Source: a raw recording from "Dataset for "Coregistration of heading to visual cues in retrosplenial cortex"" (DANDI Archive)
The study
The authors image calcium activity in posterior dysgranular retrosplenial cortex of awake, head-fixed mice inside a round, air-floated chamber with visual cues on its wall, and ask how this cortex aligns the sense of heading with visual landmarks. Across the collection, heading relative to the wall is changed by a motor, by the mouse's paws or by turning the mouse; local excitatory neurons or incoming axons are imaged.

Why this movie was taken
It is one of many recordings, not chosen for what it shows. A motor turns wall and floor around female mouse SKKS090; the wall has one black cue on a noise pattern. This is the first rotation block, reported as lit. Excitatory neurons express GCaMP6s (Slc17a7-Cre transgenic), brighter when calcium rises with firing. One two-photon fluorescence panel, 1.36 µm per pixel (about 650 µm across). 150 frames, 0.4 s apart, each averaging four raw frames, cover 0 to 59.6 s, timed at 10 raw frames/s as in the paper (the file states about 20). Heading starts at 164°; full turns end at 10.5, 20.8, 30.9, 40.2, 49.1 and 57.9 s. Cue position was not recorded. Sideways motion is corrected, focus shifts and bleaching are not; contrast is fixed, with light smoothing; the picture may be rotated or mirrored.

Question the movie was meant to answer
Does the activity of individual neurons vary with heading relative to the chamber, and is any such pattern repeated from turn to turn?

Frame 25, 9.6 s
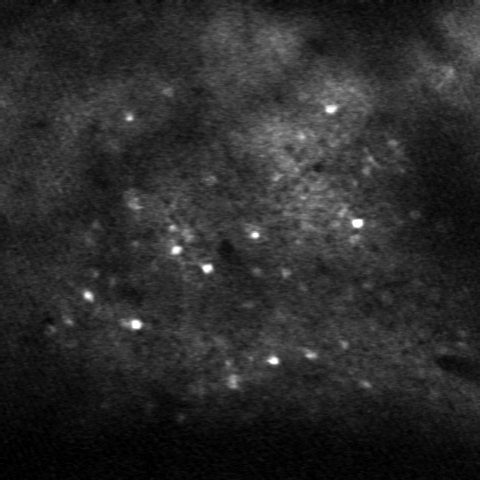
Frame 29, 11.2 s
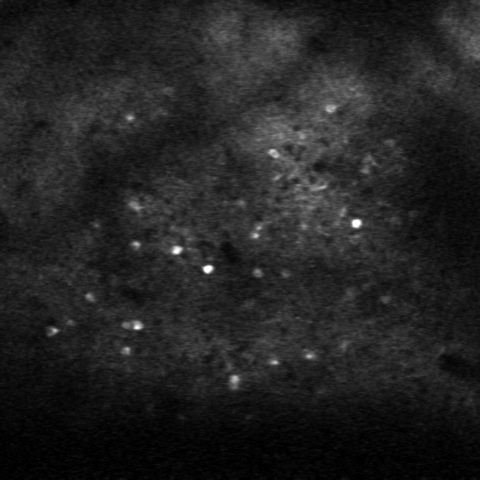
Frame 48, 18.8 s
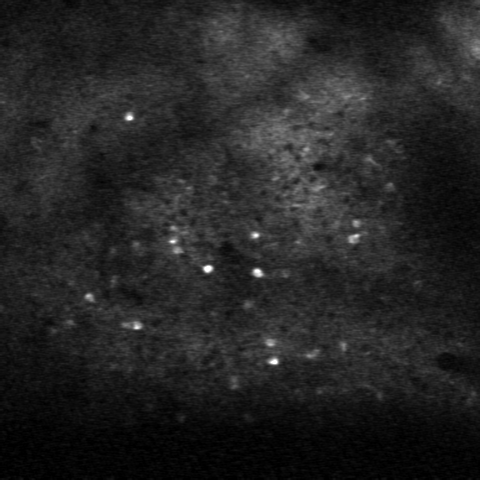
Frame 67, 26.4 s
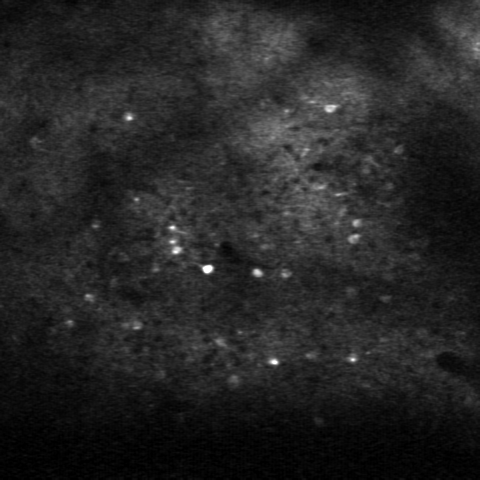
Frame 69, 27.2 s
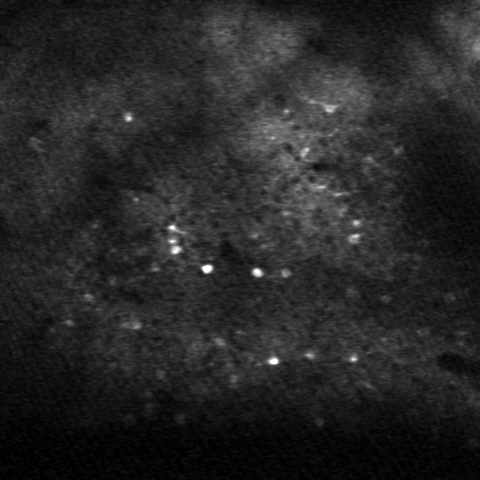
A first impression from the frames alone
Surges fit a clock of roughly 9 to 10 s, close to the turn period, so apparent heading locking may be a coincidence of rhythms. Seen (from the notes): surges near 9.4, 27.6, 38.2, 47.6 and 56.2 s. Multiples of about 9.4 s fall at 9.4, 18.8, 28.2, 37.6, 47.0 and 56.4 s, within about 0.6 s of every surge, with one beat near 18.8 s missing. The broad dimming from 0 to 0.8 s could be the tail of a further event before the recording. A fixed fraction of the turn fits less well (about 92, 68, 76 to 81, 83 and 77 to 82%). Known: arousal and vascular tone can fluctuate at around 0.1 Hz. Inference: an internal infraslow rhythm could pace the surges and, because each turn lasts about as long, mimic late-turn tuning. The period was chosen after seeing five events, so this is a hypothesis only. If the true rate is the file's 20 frames/s, the period would be about half as long.

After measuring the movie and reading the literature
Retrosplenial activity surges recur, but not like clockwork
In one head-fixed mouse whose surroundings slowly turn, five bursts of activity spread across the retrosplenial field at times that look evenly spaced about 9.4 s apart, but in a second one-minute recording of the same field, turned faster, five similar bursts come at uneven times and at different headings, so neither a tight clock nor heading explains both.

What could not be tested comes first: there is no pupil or movement trace, no stationary block, and only one minute of a recording lasting about three. The cause of the surges is inference.

The surges are real in 5 of 5 cases. The field brightens within a second or so at about 9.1, 27.4, 37.9, 47.3 and 55.9 s, more where tissue is bright and almost not at all in the darkest pixels, without lateral image shift. Each recruits 8 to 30% of 450 ROIs, above every control window (5.8% at most), but not 'most' cells.

In this clip the five onsets fit a 9.45 s clock (p 0.012 to 0.071) and also a common heading (p 0.009 to 0.022). The clock's residual is smaller, 0.56 against about 0.9 s, with one more free parameter. The turn lasts 9.61 s on average, so the two cannot be separated here. The result depends on which events count: a brightness rise at 22.5 s, larger than the accepted 47.3 s event, abolishes the clock fit (p 0.31). That rise recruits only 4.9% of ROIs, however, so leaving it out is defensible.

The comparison that counts is rec_16005649, the same field turned every 8.3 s. Five surges come 9.7, 6.5, 14.4 and 10.3 s apart. Neither the main clip's clock (R 0.32), any clock of 7 to 12 s (p 0.30 to 0.85), nor heading (onsets 151 to 328°, p 0.10 to 0.28) fits. Simulated clocks with 0.6 s jitter never score so low in 1,000 runs; with 1.5 s jitter 28% do. So a clock as tight as the reader's is rejected, a loose one is not, and weak heading bias remains possible.

Similar cells take part in both recordings: 20 of 25 surge pairs exceed the 95th percentile of control windows. This suggests one recurring kind of population event, in one mouse and one field. The nearest work opened, PMC6458908, ties slow shared activity to pupil-linked arousal, and PMC10238096 ties neuromodulatory axons to movement. Against a movement cause, residual image motion does not follow brightness. A focus component is not excluded, since structural correlation drops at some surges.

The reader's caution about tuning partly survives. In the main clip, removing surges cuts reliably repeating ROIs from 71 to 22 of 450, more than matched controls. But the raw count is within chance, masking does not lower it in 649, and 610 moves the other way under regression. I found nothing on this in the source passages read. The result is ordinary: real surges, with a rhythm that does not survive its closest replicate.

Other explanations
1. Internal clock near 9.4 s (tight about 3%, loose with at least 1 s jitter about 7%). For: main-clip fit and spectral peak. Against: 649. My scan has little power for loose clocks (20% at 1 s jitter).

2. Surges driven by heading or cue passage (about 18%). For: main-clip heading R 0.87, p 0.009-0.022; last three onsets at 75-87°. Against: no surge on turn 2; onsets spread over 151-328° in 649, where two fall within one turn and one turn has none; 0 of 5 other movies show a heading-locked field signal (best p 0.08). The test in 649 is weak with five events, and cue position is unknown.

3. Axial focus shift or vascular change (about 6%). For: structural correlation falls at some surges, to 0.68 in the main clip and to 0.61-0.62 at the 8 and 24 s events of 649, the latter just before brightness rises. Stripes present at those frames may contribute (2.9 and 3.9 times median). Against: selective recruitment, only 1-4% of ROIs dimming, decay compatible with GCaMP6s.

4. Light leak or interference (about 1%). My first stripe measure missed stripes visible by eye; the replacement finds them at 2.8-4.4 and 58.8-59.6 s in the main clip. No main-clip surge frame is flagged; in 649, 3% of near-surge frames against 11% elsewhere.

5. Wrong time base. 20 frames/s would mean about 12.5 rpm, outside the paper's 3-7 rpm; 10 frames/s is supported, though 649 and 667 slightly exceed 7 rpm even so. The surge-to-turn ratio is unaffected.

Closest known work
Nearest: PMC6458908 (opened). Head-fixed mice, cortical spiking; population rate at 0.1 Hz and below follows pupil area. Same: slow shared population changes in awake head-fixed mice. Differs: electrophysiology, abstract describes prefrontal cortex, no chamber rotation.

PMC10238096 (opened): cholinergic and noradrenergic axons, including in putative retrosplenial cortex, rise together at whisks and walking. Differs: axons, behaviour measured, no rotation.

PMC8853659 (opened): human pupil-linked cortical activity; general relevance only.

PMC10082791 (opened): source; surges not found in the passages read.

PMC6510533, PMC11209646: search results only, not opened.

Left as new: only the instance, that such events in two one-minute retrosplenial recordings are spaced near the turn period and can affect apparent heading tuning.

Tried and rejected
- My own charge that the reader's five events were cherry-picked: only partly holds. The omitted brightness rises recruit too few cells to count as surges.
- My first stripe measure: failed its positive control; replaced.
- My first peak detector: missed the 9 and 47 s events; replaced.
- Light leak, lateral motion, stripes as causes of the surges.
- 9.4 s period or heading locking in 649.
- Turn- or clock-locked field signal in 654, 667, 610, 715: leave-one-cycle-out p 0.08 or more. 715 has an uncorrected 7.4 s spectral peak, p 0.042.
- Could the excerpting or averaging produce it? Averaging four raw frames limits timing to about 0.4 s and rigid registration moves pixels but does not create field brightening. The 60 s excerpt does matter: five events make a chance rhythm plausible.

